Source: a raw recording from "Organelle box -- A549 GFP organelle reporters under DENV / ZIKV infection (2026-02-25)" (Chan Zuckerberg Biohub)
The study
Live human lung adenocarcinoma A549 cells, each well with one GFP-tagged organelle marker, were filmed with dengue virus, with Zika virus or uninfected (two control wells). For this marker there are 9 dengue, 9 Zika and 16 control fields.

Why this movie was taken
It is one field of the dengue well C5, part of a systematic collection and not chosen for what it shows. Left panel: GFP-tagged GOLGA2, a Golgi marker, as the archive's maximum projection, which may not span the full cell depth (gamma 0.7, fixed contrast; the brightest parts can saturate). Right panel: label-free phase of the same field, one plane, reconstructed from brightfield. Only a minority of cells on this plate appear to carry the tag, and no channel reports which cells are infected. Spinning-disk confocal, 0.352 µm per pixel. Only 4 frames, at 0, 6, 12 and 18 h after the first; filming began a few hours after virus addition, dose not given. Cells can move, divide or detach unseen between frames. Bleaching, drift and focus are uncorrected. Fields of one well may overlap and are not independent replicates.

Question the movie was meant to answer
Do the GOLGA2 signal and the appearance of the cells change over 18 h in a dengue-exposed well, and if so how and in which cells?

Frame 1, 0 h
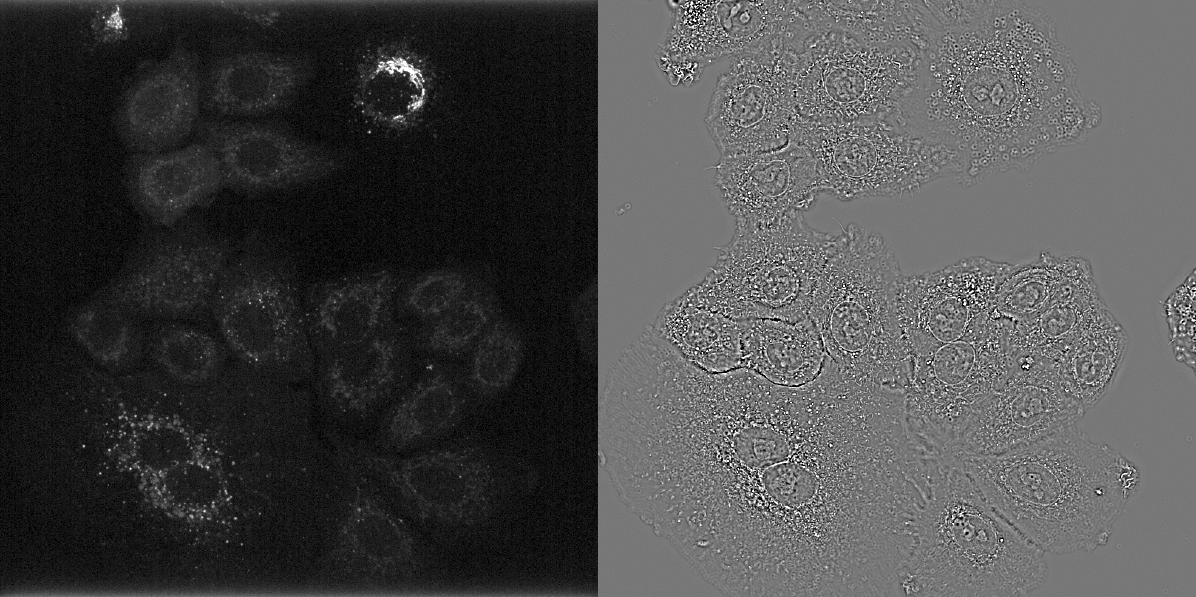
A549 cells make secreted and membrane proteins in the ER and pass them to the Golgi. There GOLGA2 (GM130), a matrix protein on the cis face, helps tether arriving vesicles and link the stacks into a ribbon, usually beside the nucleus. Dengue uses the same route: from other work, it replicates on remodelled ER membranes, buds into the ER, and matures in the Golgi, where furin cleaves prM. The experiment asks whether that load, or the cell's response to it, changes the ribbon's shape, position or amount.

At this first time point, already hours after virus addition, the cells are spread and joined in islands, with intact nuclei and no widespread rounding. One flattened cell at an island's edge clearly carries the tag: its Golgi forms a thick crescent hugging the nucleus, with scattered puncta nearby, so the ribbon is largely assembled. A second bright cluster sits in a cell at the field's upper border. A giant binucleate cell instead has separate dots around both nuclei, overlapping a granule-rich zone in phase; these could be dispersed Golgi elements or autofluorescent lysosomes. The dim haze and specks in most neighbours are probably autofluorescence or very weak tag. Nothing here shows which cells are infected.

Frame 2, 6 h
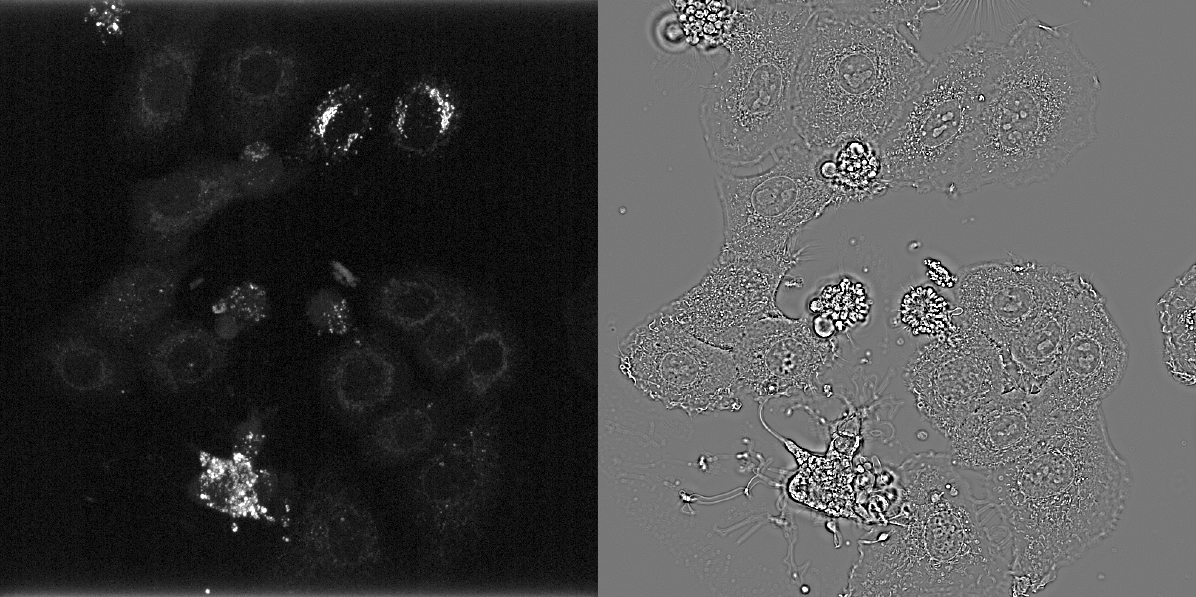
Within these 6 h several cells have died or begun dying, while most neighbours stay spread with intact nuclei. The giant binucleate cell has pulled in to a small vesiculated body, leaving retraction fibres and fragments. Four other cells, one at the upper border, one in the upper island and two centrally, are now rounded and blebbed, which suggests apoptosis. From other work, dengue can kill A549 cells, though there death was scored at 48 h (PMC3817122); infection is unmarked here, and stress or ordinary turnover remains possible.

The upper-border cell, whose bright cluster sat compactly beside its nucleus, now has that signal split into packets among its blebs. If it carried the tag, its Golgi came apart as the cell died.

The giant cell's dots are now packed together and much brighter; summed over the cell, the signal rose at least 1.6-fold. Collapse concentrates signal and dying cells autofluoresce, so this is not evidence of more GOLGA2. Similar specks in the central dying cells, which showed no clear ribbon earlier, favour autofluorescent lysosomes.

Where one tagged cell sat, two neighbours now carry the tag, probably daughters of an unseen division. Each has Golgi clumps flanking its nucleus plus puncta. Because the Golgi disperses in mitosis and then reassembles, this looser arrangement cannot be assigned to dengue.

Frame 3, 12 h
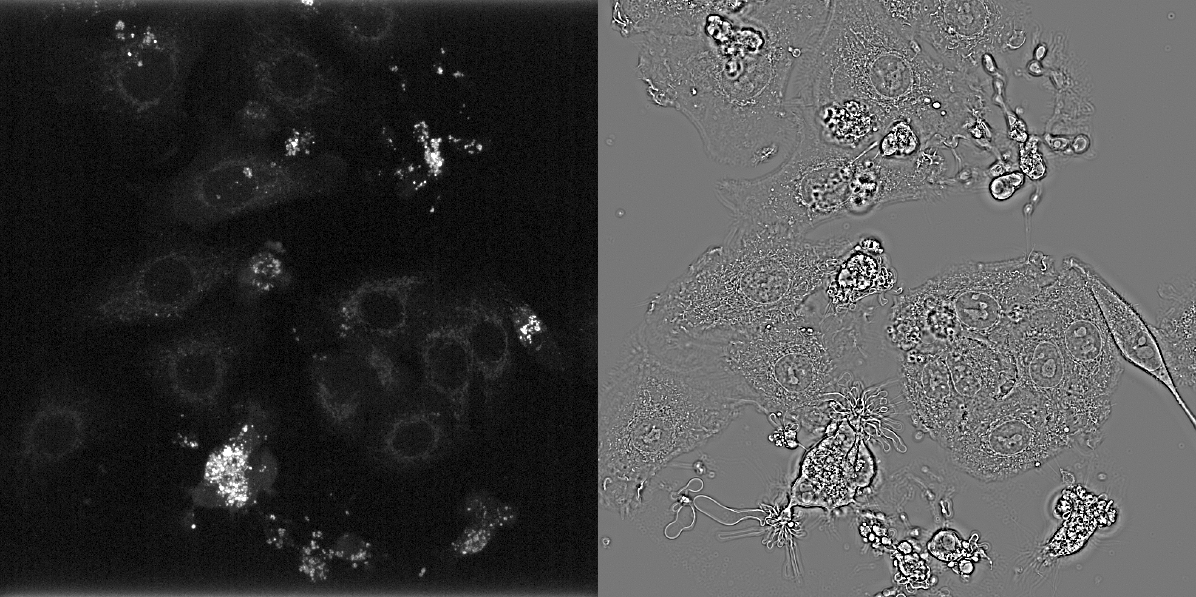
Death continues and now includes the tagged pair. Where one spread cell had perinuclear Golgi clumps there are beaded apoptotic bodies with the bright signal broken into packets among them; beside the other's place lies a new compact bright corpse. Together these hold about nine-tenths of the pair's earlier bright signal, saturation and corpse autofluorescence aside, so probably both cells died here. From other work, caspases cleave several golgins during apoptosis (PMC4635215), so Golgi breakup probably accompanies death; a 6 h gap cannot show which began first.

A spindle-shaped cell with bright juxtanuclear Golgi has appeared beside the right-hand island. It lies about 80 µm from the pair but only about 20 µm from the field edge, so it more likely entered from outside than escaped from the pair.

Two large, dim cells along the bottom have also shrunk into vesiculated remnants and now carry bright granules. Because they showed no ribbon earlier, this strengthens the autofluorescence reading.

Survivors keep intact nuclei and a faint perinuclear haze. In the right-hand island, where one cell had a single nucleus, two nuclei now lie pressed together with the haze at their outer sides, probably a division. Granular bodies lie within the outlines of some survivors, perhaps engulfed corpses or ones resting on top. Dengue could drive the deaths, but this field alone cannot establish that.

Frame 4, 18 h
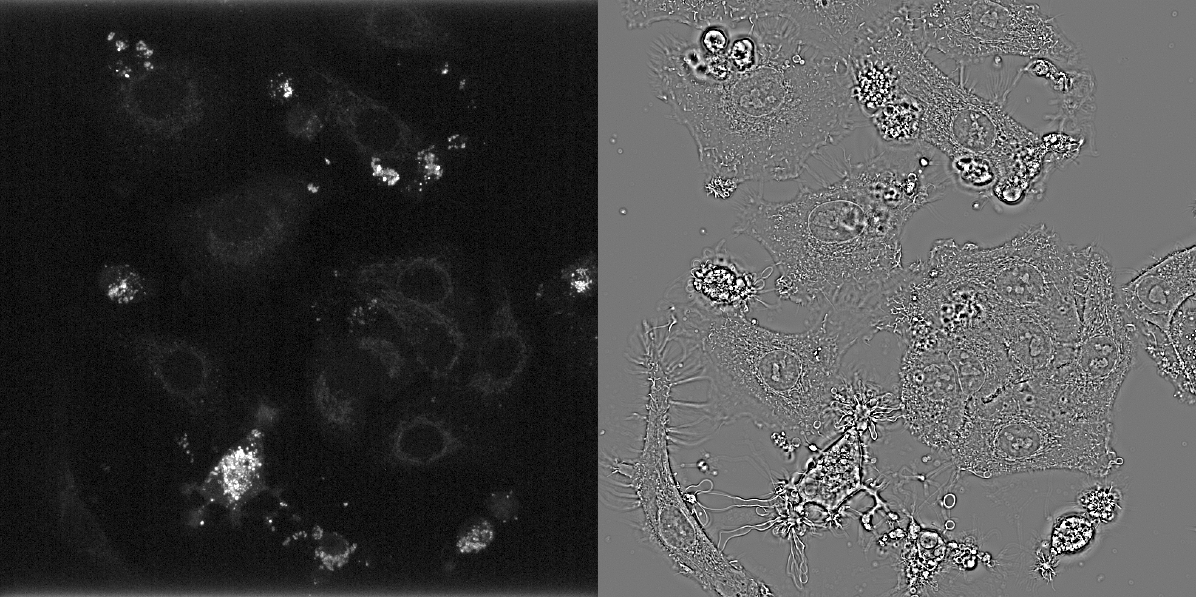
Death slows, and the survivors spread and move among the remains. Most continue as flat cells with intact nuclei. The spread cell at the lower left is gone from its place, and a long narrow cell lined with retraction fibres now runs there; it is probably the same cell, drawn in by migration or by early detachment, and its nucleus is still intact. Another spread cell on the left is gone, and a granular, speckled body lies near its place; it could be that cell's remnant or the neighbouring corpse displaced, since that corpse has left its earlier position.

The tagged pair's debris has become fewer, more compact clusters along the margin of an upper-island cell that has moved toward it. Granular material within the right-hand island has stayed with its cells, while its specks are dimmer and more scattered. Both suit corpse clearance by neighbours, which airway epithelial cells can perform (PMC7448217), but engulfment is unproven.

The spindle cell has probably moved to the right border, where a bright, compact cluster lies in a spread cell, so its Golgi appears to stay gathered.

Survivors' faint signal still rings their nuclei as a fine mesh, unlike a one-sided ribbon, so it is probably ER or mitochondrial autofluorescence. GOLGA2 change is therefore readable in very few cells and inseparable from death; linking it to dengue needs an infection marker.

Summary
A549 cells send new secreted and membrane proteins from the ER to the Golgi, where GOLGA2 helps tether vesicles and link stacks. Dengue is known to use this route for its own particles. At 0 h the cells were spread in islands; one clearly tagged cell held a thick Golgi crescent around its nucleus, an upper-border cell held a compact bright cluster, and a giant binucleate cell held scattered bright dots. By 6 h the giant cell had collapsed onto retraction fibres and four others, including the upper-border cell, were rounded and blebbed, suggesting apoptosis. Two neighbouring tagged cells, probably daughters of an unseen division, had Golgi clumps flanking their nuclei. By 12 h bright packets among beaded bodies and a compact corpse had replaced that pair, two large cells at the bottom had died, and a tagged spindle cell had appeared, probably from outside the field. One surviving island cell had probably divided. By 18 h death had slowed: about five cells died in the first interval, four in the second and at most one in the third. Survivors kept intact nuclei, some beside or beneath corpses, while one cell at the lower left had narrowed sharply. In the followed tagged cells the signal thus went from ordered perinuclear Golgi to fragments as they died.

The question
Partly. Cell appearance clearly changes: shrinkage, blebbing and fragmentation appear at 6 h and continue by 12 h, while many cells survive to 18 h. GOLGA2 changes readably in the tagged cell or its probable daughters: crescent at 0 h, flanking clumps at 6 h, packets in debris at 12 and 18 h; and probably in the upper-border cell, whose cluster split into packets by 6 h. The pair's first change could follow division; the rest accompanies death. The tagged spindle cell keeps a gathered Golgi.

Brightening in the collapsed giant cell and other corpses is probably concentrated or autofluorescent material: in a Zika field with no clearly tagged cell, a collapsing cell brightens in the same way. Survivors' faint mesh also rings nuclei in uninfected fields, so it shows no Golgi response.

Three uninfected fields filled with spread, dividing cells and showed almost no blebbed corpses. A second field of the dengue well also gained several corpses, yet its living tagged cells kept compact juxtanuclear Golgi throughout. Death thus looks commoner in the dengue well, but this is one well and infection is unmarked. In other cell types, dengue disperses GM130 staining by 48 h (PMC8648732), later than most of this film, so a Golgi response may simply lie ahead.

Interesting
1. The tagged pair's remains form beaded strings at 12 h. They resemble the beaded protrusions by which apoptotic monocytes shed bodies (PMC4490561), and could spread Golgi material, or virus if infected, to neighbours. The shape is clear; the mechanism is a guess. Test with minute-scale imaging, annexin V, caspase inhibition and viral antigen staining.

2. The giant binucleate cell, rich in bright granules at 0 h, was among the first to collapse, and its remnant persisted through 18 h. Giant binucleate cells with scattered dots in three uninfected fields all survived 18 h, so nuclear number and granules alone do not doom a cell; infection or another stress may have added to them. Confidence is low from one cell. Compare death by nuclear number across all dengue and control fields, with viral antigen and spectral imaging.

3. The spread lower-left cell of 12 h is probably the narrow cell lined with retraction fibres at 18 h. It could be migrating, or retracting before death as the giant cell apparently did. Identity is fairly likely, cause unknown. Denser tracking with a caspase reporter and infection marker would separate these.

